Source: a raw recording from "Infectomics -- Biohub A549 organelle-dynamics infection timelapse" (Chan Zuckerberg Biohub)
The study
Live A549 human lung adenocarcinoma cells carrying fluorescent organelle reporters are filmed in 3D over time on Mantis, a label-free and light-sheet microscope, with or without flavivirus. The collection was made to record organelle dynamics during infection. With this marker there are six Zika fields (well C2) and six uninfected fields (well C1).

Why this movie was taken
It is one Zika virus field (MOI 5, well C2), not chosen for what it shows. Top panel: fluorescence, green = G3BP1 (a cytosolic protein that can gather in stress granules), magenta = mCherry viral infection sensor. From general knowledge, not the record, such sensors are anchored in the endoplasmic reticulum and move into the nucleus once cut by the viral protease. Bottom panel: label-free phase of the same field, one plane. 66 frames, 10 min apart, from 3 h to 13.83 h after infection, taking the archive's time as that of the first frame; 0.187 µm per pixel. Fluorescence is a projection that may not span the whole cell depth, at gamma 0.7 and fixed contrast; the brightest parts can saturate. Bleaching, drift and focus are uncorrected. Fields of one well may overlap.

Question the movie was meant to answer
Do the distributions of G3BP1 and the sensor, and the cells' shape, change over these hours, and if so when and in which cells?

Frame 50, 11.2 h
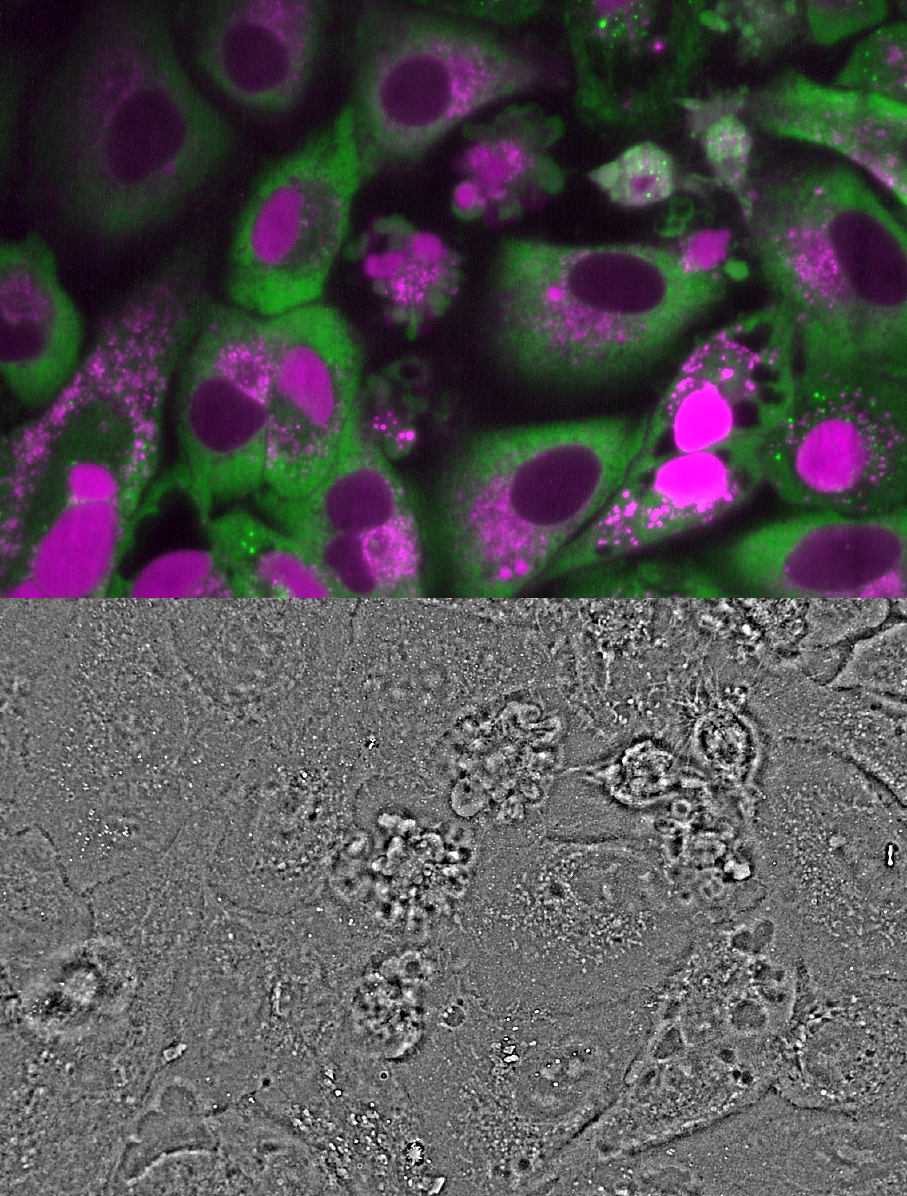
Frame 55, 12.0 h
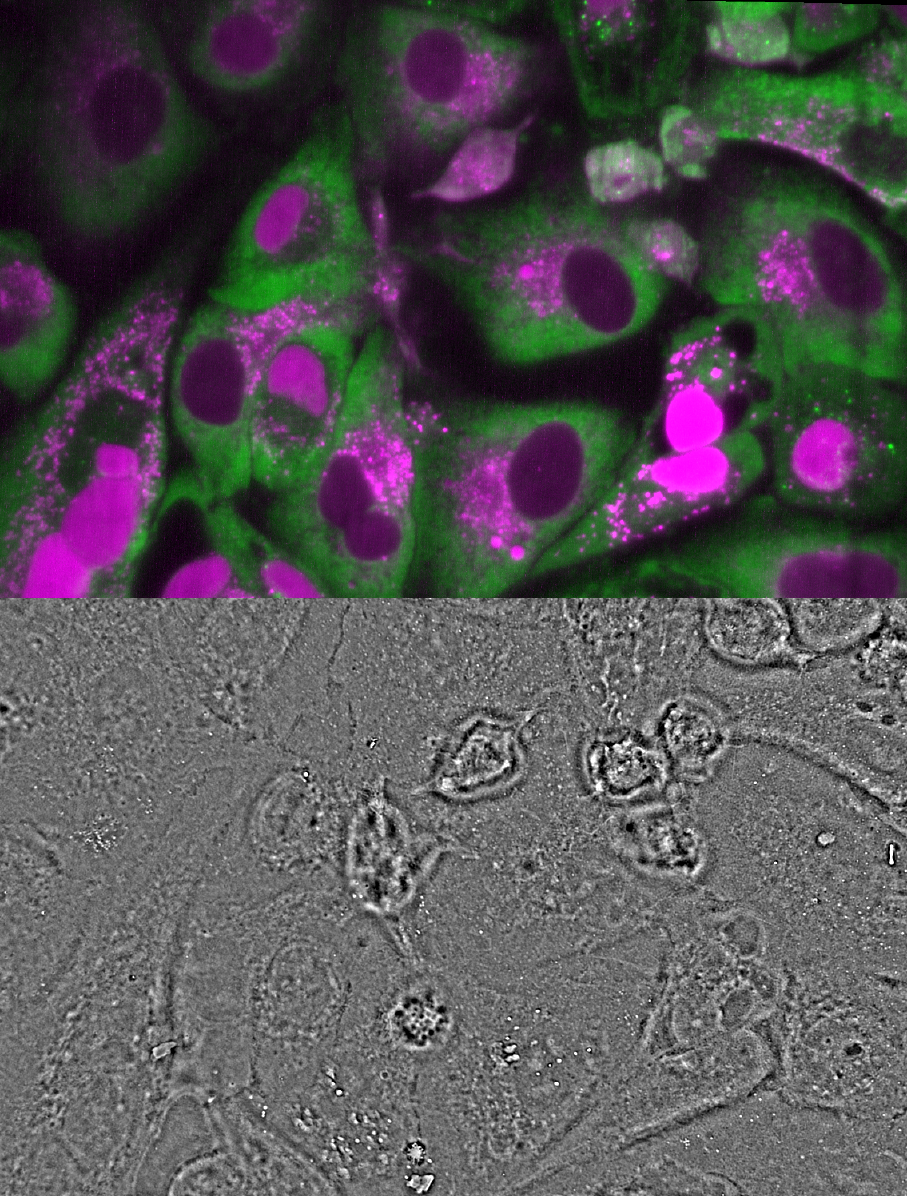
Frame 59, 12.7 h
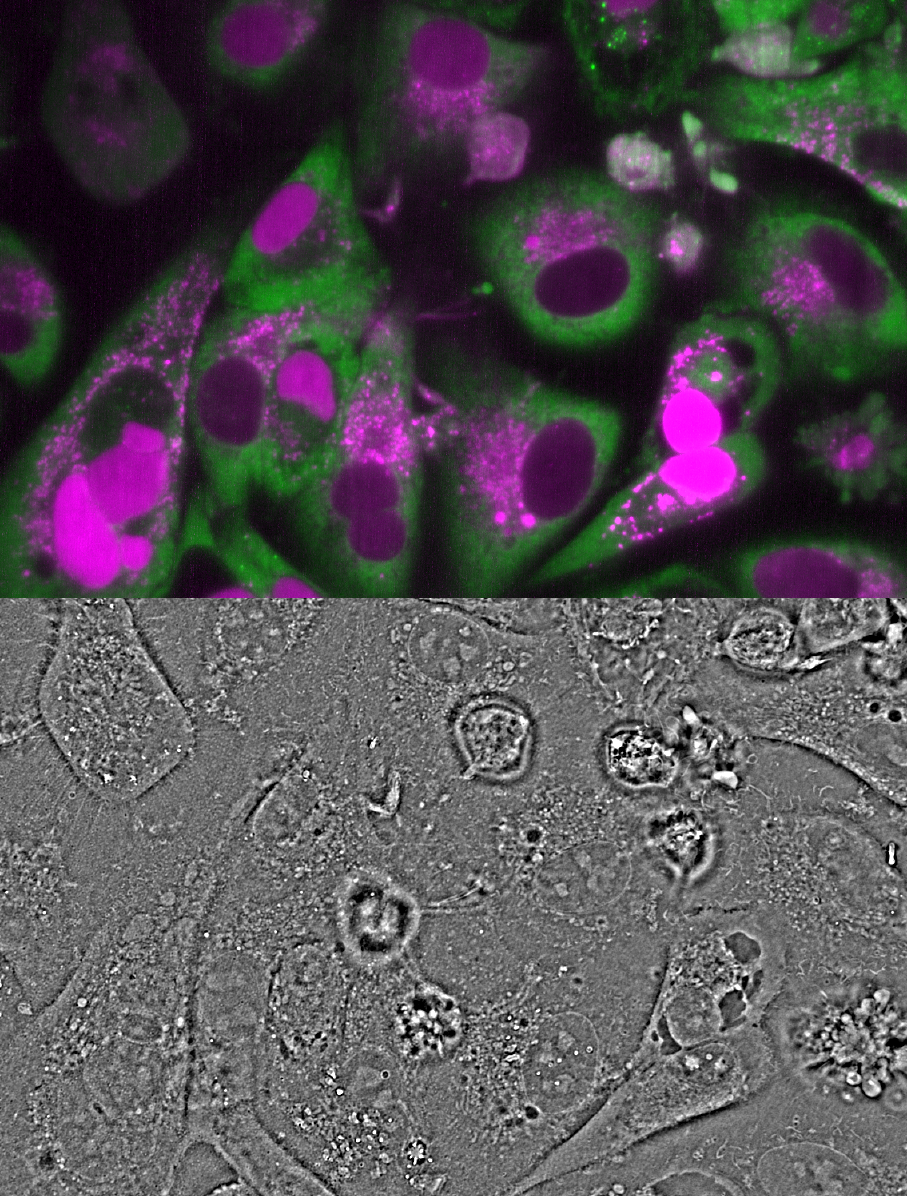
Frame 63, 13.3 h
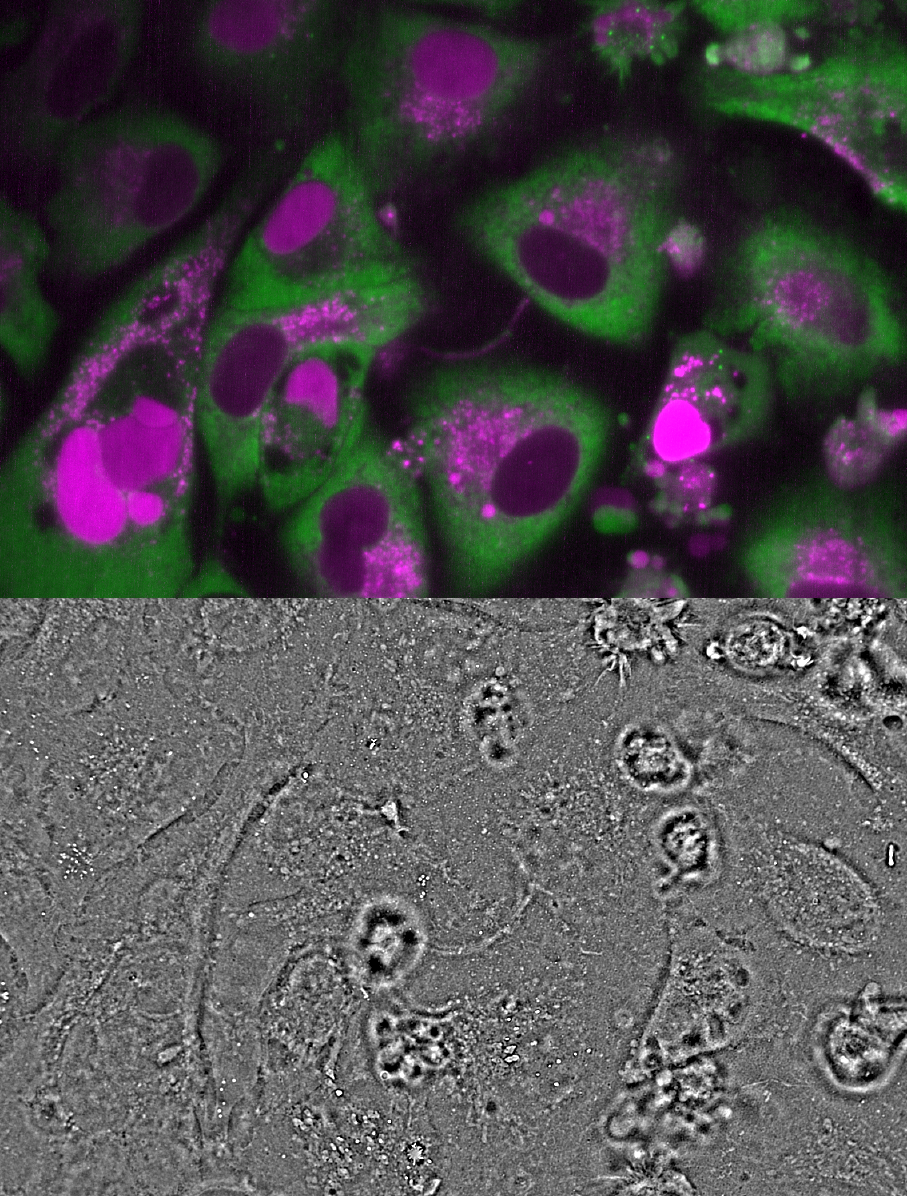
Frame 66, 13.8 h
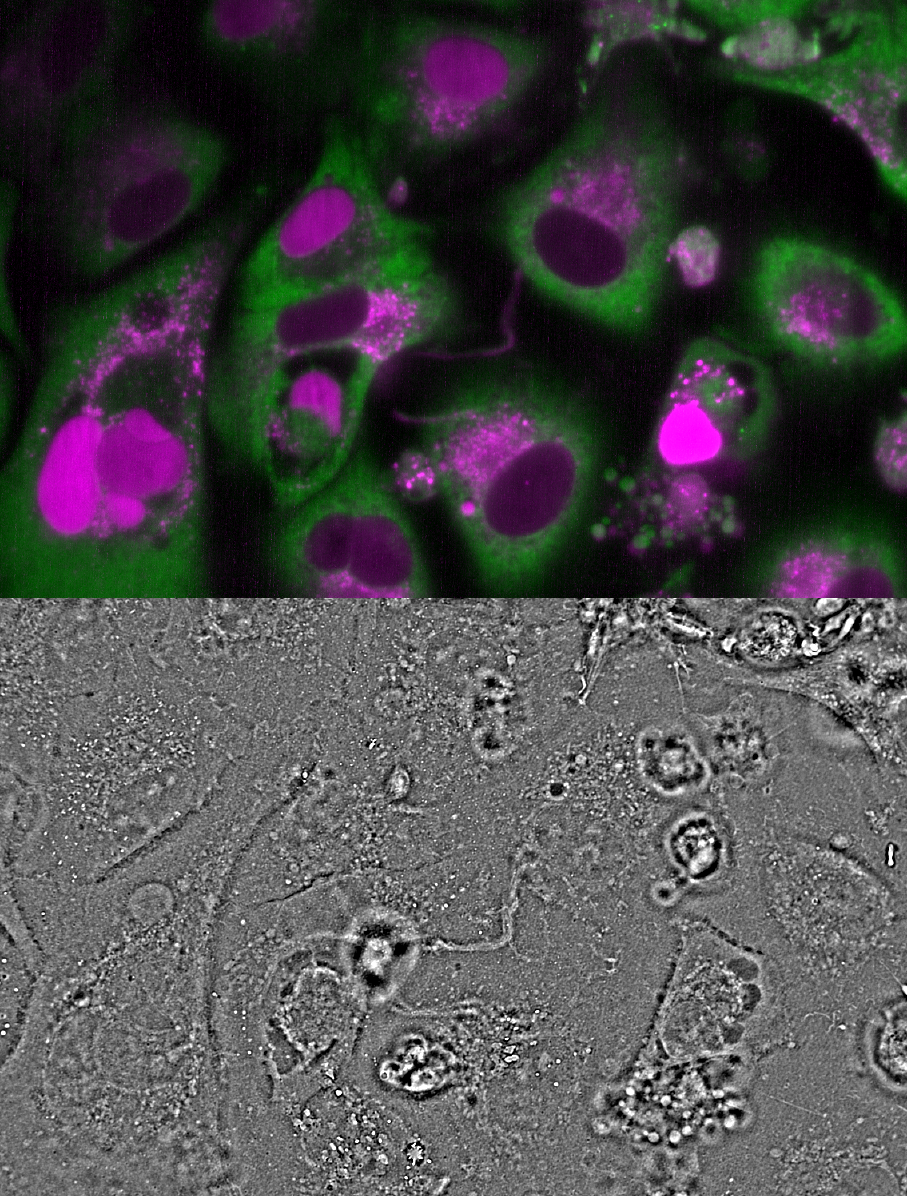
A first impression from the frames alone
A long sensor-positive, G3BP1-poor thread appears to join a dying cell's remnant to a living dark-nucleus cell. The notes do not mention this. From about 12.5 h the frames show a thin thread, visible in both sensor and phase, running from the refractile corpse toward the dark-nucleus cell. It is nearly straight at 12.8 h and bent or slack from 13.3 to 13.8 h, as if tension was lost. It carries sensor signal but little G3BP1. Known candidates are a retraction fibre or apoptotic membrane protrusion drawn out as the corpse shrank, a tunnelling nanotube, or a trailing tether of the living cell. Inference: if the lumen is continuous, it could carry ER or viral material to an apparently uninfected cell. That cell's nucleus stays dark to the end, so transfer is not supported.

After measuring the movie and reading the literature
Dying cell and a neighbour share a thread
In one of eight cell deaths viewed in this film, a thin thread lay between the rounded dead cell and a living neighbour for over an hour and then went slack, with no sign that the neighbour's infection sensor switched on.

What cannot be settled comes first. Without a z-stack or membrane label, whether the thread joins, touches or merely passes under the neighbour is unknown. Its origin was testable only in part, and the test failed where it mattered most.

One cell, probably infected because its nucleus was bright with sensor (434 to 648 units before death, against about 100 in its neighbour), blebs at about 11.2 h and rounds into a refractile corpse. A thread then lies between it and a dark-nucleus neighbour. It is real: visible in sensor, phase and weakly G3BP1 from 12.67 to 13.83 h, and stronger than all shifted control paths at frames 60, 61 and 63, though these were few (6-10). The projection did not make it, because the single-plane phase image shows it too. The projection could make an overlap look like a join.

At 12.0 h the dying cell has a pointed arm reaching toward the neighbour. By eye the arm thins through 12.2-12.5 h into the thread. Measured, the arm is clear at frame 55 and weak at 56, but at 57-58 no line stands out from control paths. Descent from the arm is therefore an inference. A second tether ran from the same corpse to another cell.

The straight-to-slack change is measured on one hand-traced path per frame: path over chord 1.00-1.03 until 13.17 h, 1.12-1.13 until 13.67 h, 1.30 at 13.83 h. The ends did not approach overall; path grew from 21 to 34 µm and chord from 21 to 26 µm, without stage shift. Exposure of hidden or stuck thread as the neighbour moved is my inference. Tension was not measured.

The thread is G3BP1-poor, not free: green/red about 0.15-0.22 in the cleanest frames, nearer the corpse (0.5) than the neighbour's periphery (3-4.6). This does not name the donor. A comparable thread in another field has 1.1-1.3.

The neighbour's nuclear sensor does not rise during the 70 minutes seen, which may be too short for a new infection to show.

Such threads are uncommon here: one persistent in eight deaths viewed, plus one single-frame thread. One of five other movies has a comparable event. An uninfected field has a rounded cell with fibres to neighbours, so nothing ties this to virus.

Retraction tracks from dying influenza-infected A549 cells are published, as are dying-to-living nanotubes in PC12 and Zika-induced nanotubes in A549. I read this as one more retraction fibre (about 65%), an ordinary structure. A conduit is not excluded and has no support.

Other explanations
1. Thread formed anew between frames 57 and 59: nanotube or active apoptotic protrusion, including a Zika-induced nanotube (about 17%). For: the untracked gap; Zika-induced nanotubes are reported in A549 and dying-to-living nanotubes form within minutes, faster than the 10-min sampling. Against: an arm was already there; actin, lumen and transfer untested. 2. Trailing tether of the living cell, or mixed (about 15%). For: the part nearest the neighbour lengthens with it and reaches the nuclear rim in projection. Against: low G3BP1, first segment at the corpse. 3. Debris (about 2%): disfavoured, it meets the corpse edge in phase from frame 59 to 66. Chance overlap at the far end without attachment is compatible with all of these and NOT excluded. 4. Imaging artefact (about 1%): seen in three channels, one of them a single-plane phase image; the projection cannot create it.

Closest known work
Nearest opened: PMC12528690 (passages): apoptotic adherent cells, including influenza-infected A549, leave thin actin-rich membrane tracks by retraction. Same: A549, death in a virus-infected culture, retraction. Differs: tracks stay on the substrate within the former outline and become vesicles; here a thread spans toward a neighbour, virus Zika. Left as new: only the single example and its straight-to-slack course.
PMC5485076 (opened, Methods and first Results): UV-killed PC12 cells joined to living cells by phosphatidylserine-positive nanotubes, most lacking F-actin. Same: dying-to-living link. Differs: outgrowth in minutes, markers shown.
PMC10723532 (opened, passages): Zika NS1 induces actin nanotubes, also in A549 at 24 h, carrying viral proteins. Same virus and cell line. Differs: filaments hover; donors not described as corpses in the passages read.
PMC4572865 (opened, passages): stressed PC12 cells form microtubule-containing nanotubes before execution of apoptosis.
PMC4490561 (abstract only): beaded apoptotic protrusions in monocytes.

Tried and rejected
Continuous tracing of the arm into the thread: fails the null-path test at frames 57-58, weak at 56; my earlier firm statement is withdrawn. Stage drift as cause of the bend: rejected (phase; whole-frame green correlation gave jumps up to about 10 px because cells move, and was not used). Sensor switch in the neighbour: none seen. 'Threads are G3BP1-poor' as a rule: rejected, C2_002000 thread has ratio 1.1-1.3. Living cell's perinuclear ratio: unusable, negative. Threads as a usual result of death: rejected, 1 persistent in 8.

